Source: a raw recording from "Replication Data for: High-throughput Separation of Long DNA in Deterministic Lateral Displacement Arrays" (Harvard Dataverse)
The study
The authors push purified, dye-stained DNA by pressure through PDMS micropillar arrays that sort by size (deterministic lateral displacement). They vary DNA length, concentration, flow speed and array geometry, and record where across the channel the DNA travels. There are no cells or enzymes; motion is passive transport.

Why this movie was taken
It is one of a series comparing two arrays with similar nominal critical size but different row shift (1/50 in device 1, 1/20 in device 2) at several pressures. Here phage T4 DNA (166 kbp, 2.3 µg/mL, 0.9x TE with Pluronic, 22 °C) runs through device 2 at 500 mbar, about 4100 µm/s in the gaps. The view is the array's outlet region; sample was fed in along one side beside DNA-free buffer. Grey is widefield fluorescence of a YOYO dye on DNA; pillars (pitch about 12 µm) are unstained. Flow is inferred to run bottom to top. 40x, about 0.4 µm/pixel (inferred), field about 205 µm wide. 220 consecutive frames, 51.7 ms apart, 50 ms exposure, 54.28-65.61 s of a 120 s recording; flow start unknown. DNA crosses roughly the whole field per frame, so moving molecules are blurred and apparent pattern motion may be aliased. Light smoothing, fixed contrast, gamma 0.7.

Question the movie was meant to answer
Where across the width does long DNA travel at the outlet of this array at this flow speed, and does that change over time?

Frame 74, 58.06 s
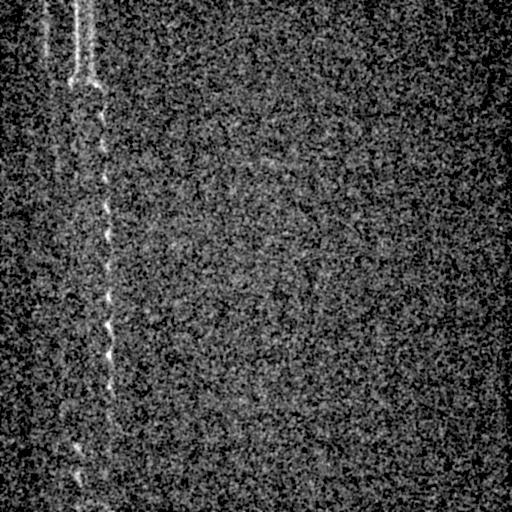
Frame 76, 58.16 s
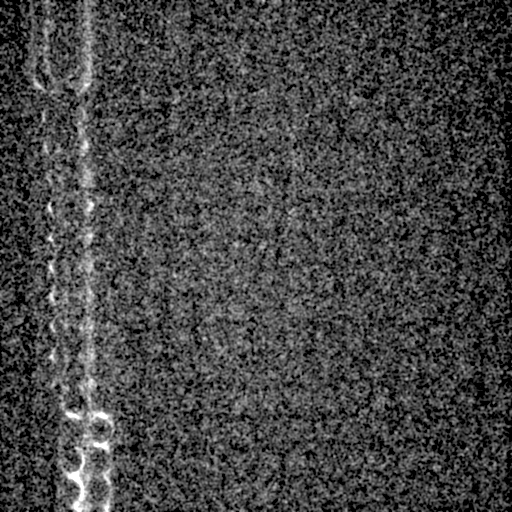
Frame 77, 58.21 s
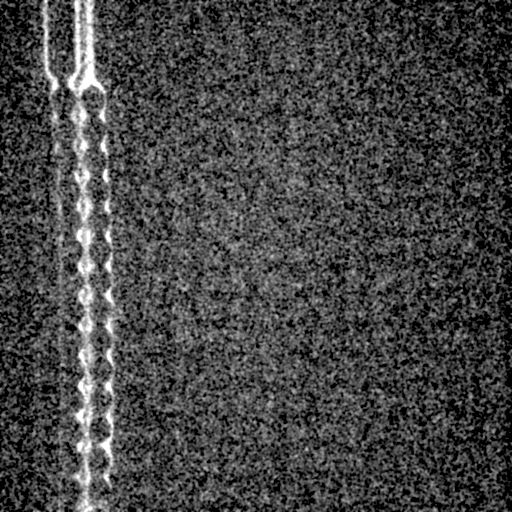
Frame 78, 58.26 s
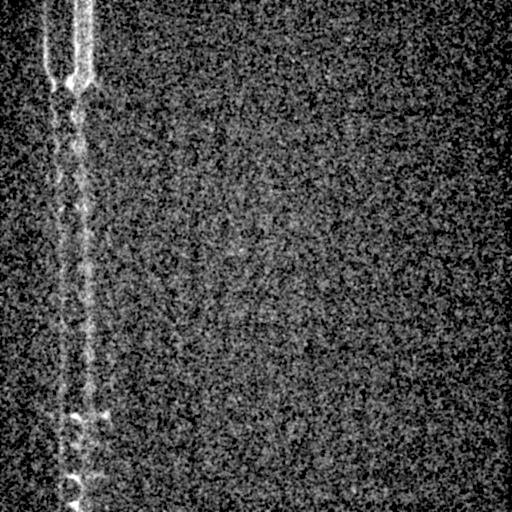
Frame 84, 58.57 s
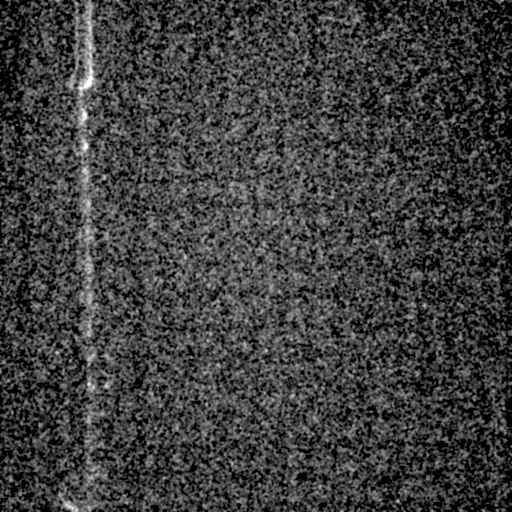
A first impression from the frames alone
Each gap seems to carry two distinct DNA paths: a sharp beaded one beside the pillar nearer the hugged side, and a smoother one nearer mid-gap. Seen: sharp DNA chains bulge toward the same side in three different gaps (outer row 58.06, 58.21, 62.87 s; main stream 58.68, 59.25 s; side lane 58.16, 58.78, 62.45 s). Smoother DNA runs a few micrometres farther out in the main stream and side lane (58.88, 59.09, 63.02 s). In the sampled frames the outer row shows only the beaded path. The exit lines repeat this offset, about 13 versus 18 µm and 30 versus 36 µm. Aligned symmetric pillars should not favour one flank, so the asymmetry is probably inherited from the shifted rows. Established: in lateral displacement arrays, bumped objects ride beside the pillar that displaces them. DNA crossing a gap in milliseconds has no time to relax before the next pillar. Inference: the aligned rows may freeze the position within the gap, making the exit line a readout of bumped versus non-bumped DNA, or of which pillar a molecule last passed. The notes link flank to exit line but do not connect the pattern across all three gaps or to transport mode.

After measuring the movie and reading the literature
DNA leaves each pillar gap along two flanks
In the last aligned pillar rows, DNA in two of the three occupied gaps runs along both neighbouring pillars and less down the middle, and which pillar it runs beside decides which line it leaves by; beads appear on both sides, so they do not mark a special kind of DNA path.

What failed first: the claim of a sharp beaded path on one side and a smooth path on the other is not confirmed. Beads occur on both flanks (side-lane bright frames: 46 left, 37 right of 220), and integrated bead contrast is similar. The right path is only broader and, in the main stream, steadier. The link to bumped versus non-bumped DNA could not be tested: each molecule crosses the field within one exposure and there are no rigid beads of known size.

What holds is a double path. In 2 of the 3 occupied gaps, DNA between rows forms two lateral peaks with a dip between them that bootstrapping over frames supports. The third, outermost gap has only the left path (43 frames to 0). The flanks brighten mostly in different frames, and joint events are about as common as chance. The dip is partial: in the main stream 9 frames have DNA mid-gap with neither flank raised.

Each flank has its own way out. In 5 of 5 tracks the flank's brightness predicts its exit line, well above time-shifted controls and in both halves of the movie. The right flank of the main stream and the outer gap share a line, because they meet behind the last pillar. Since the lines stay apart in smooth channels without pillars, blur or slow zones between pillars cannot alone have made them.

The pattern repeats in the one other movie that could show it, at 10 mbar: all 5 gaps have paired lobes, and 7 of 8 flank tracks match the predicted exit line best; one does not.

The likeliest account is ordinary flow-lane geometry. The rows stop shifting about ten rows before the exit, and at 500 mbar the fluctuation dip shows no trend along them, as expected if position in the gap is frozen. That beads mark any path close to a pillar is inference. Two things count against a complete account: simple lane filling does not predict the mid-gap dip, and at 10 mbar the dip deepens downstream, so forces on the polymer or varying focus may contribute.

The more novel idea, that larger DNA objects ride the bump side, is weak: left events are brighter in all 4 gaps tested at 10 mbar, but clearly so in only 1, the side-lane exit lines are alike at 500 mbar, and optical tilt is not excluded.

The source paper describes DNA blobs between rows and plots outlet distributions; the passages read do not mention flanks within a gap. What is new is small: flank position and its exit line, in one device at two pressures.

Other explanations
(a) One continuous distribution, with lobes made by blur or dwell: ~15%. Against: flank events are mostly separate, time-shift nulls fail, and lines stay apart in smooth exit channels. For: partial trough, 9 main-stream frames with mid-gap events only. (b) Polymer forces (hoop stress, lift) moving DNA to the flanks within the aligned rows: ~25% as a contributor. For: at 10 mbar the fluctuation trough falls downstream, 13-16 to 7, 24-26 to 17, 24-28 to 13 in three gaps (less clearly in the fourth, 10-15 to 8). Against: no trend at 500 mbar. Focus varying along the field is not excluded. (c) Optical tilt or pillar shape making left look sharper: ~25% as a contributor; dark rims on one side. Against as sole cause: side-lane left and right are alike. (d) Single DNA draped over a pillar giving both tracks: <5% as the general case; cross-pillar r = -0.05 and 0.04, though rings round pillars do occur below y~400.

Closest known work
Nearest opened: PMC9611613, the source. Same data; it describes DNA blobs in slow zones between rows. Left as new: the two flank positions within a gap and their one-to-one exit lines. PMC10893274 (passages opened): DNA-poor zones and vortices between pillars in quadratic arrays, other flow regime. PMC10603618 (passages opened): depleted zones and vortex pairs around pillars in concentrated DNA; here the DNA is dilute and no vortices are claimed. PMC6110767 (abstract only): flow lanes visualised in sieve-based lateral displacement, the general principle. PMC13118485 (abstract only): outlet reached by particles and clusters of a given size; abstract mentions no position within a gap.

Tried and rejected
Pillar draping as cause of paired tracks (cross-pillar r ~0). Frame-to-frame memory (lag-1 r -0.13 to 0.16). 'Left objects are brighter' as a general result (1 of 4 gaps significant). Pillar centres interpolated for DNA-filled columns came out ~1.3 um left of the symmetric axis of the DNA pattern (my reading), so L and R were judged about ~7.2 um. Outer columns spread in both movies while mid-field columns stay straight; treated as image distortion or device shape. Artefacts of processing: saturation is 0.05% of pixels. Averaging cannot have made the two tracks, since single frames show one or the other, but 50 ms exposure merges all molecules passing, 1 px smoothing and blur limit the in-gap separation, and folding assumes all rows alike. Gamma was inverted before measuring. The excerpt is 11.3 s of 120 s, so slow change is untested.

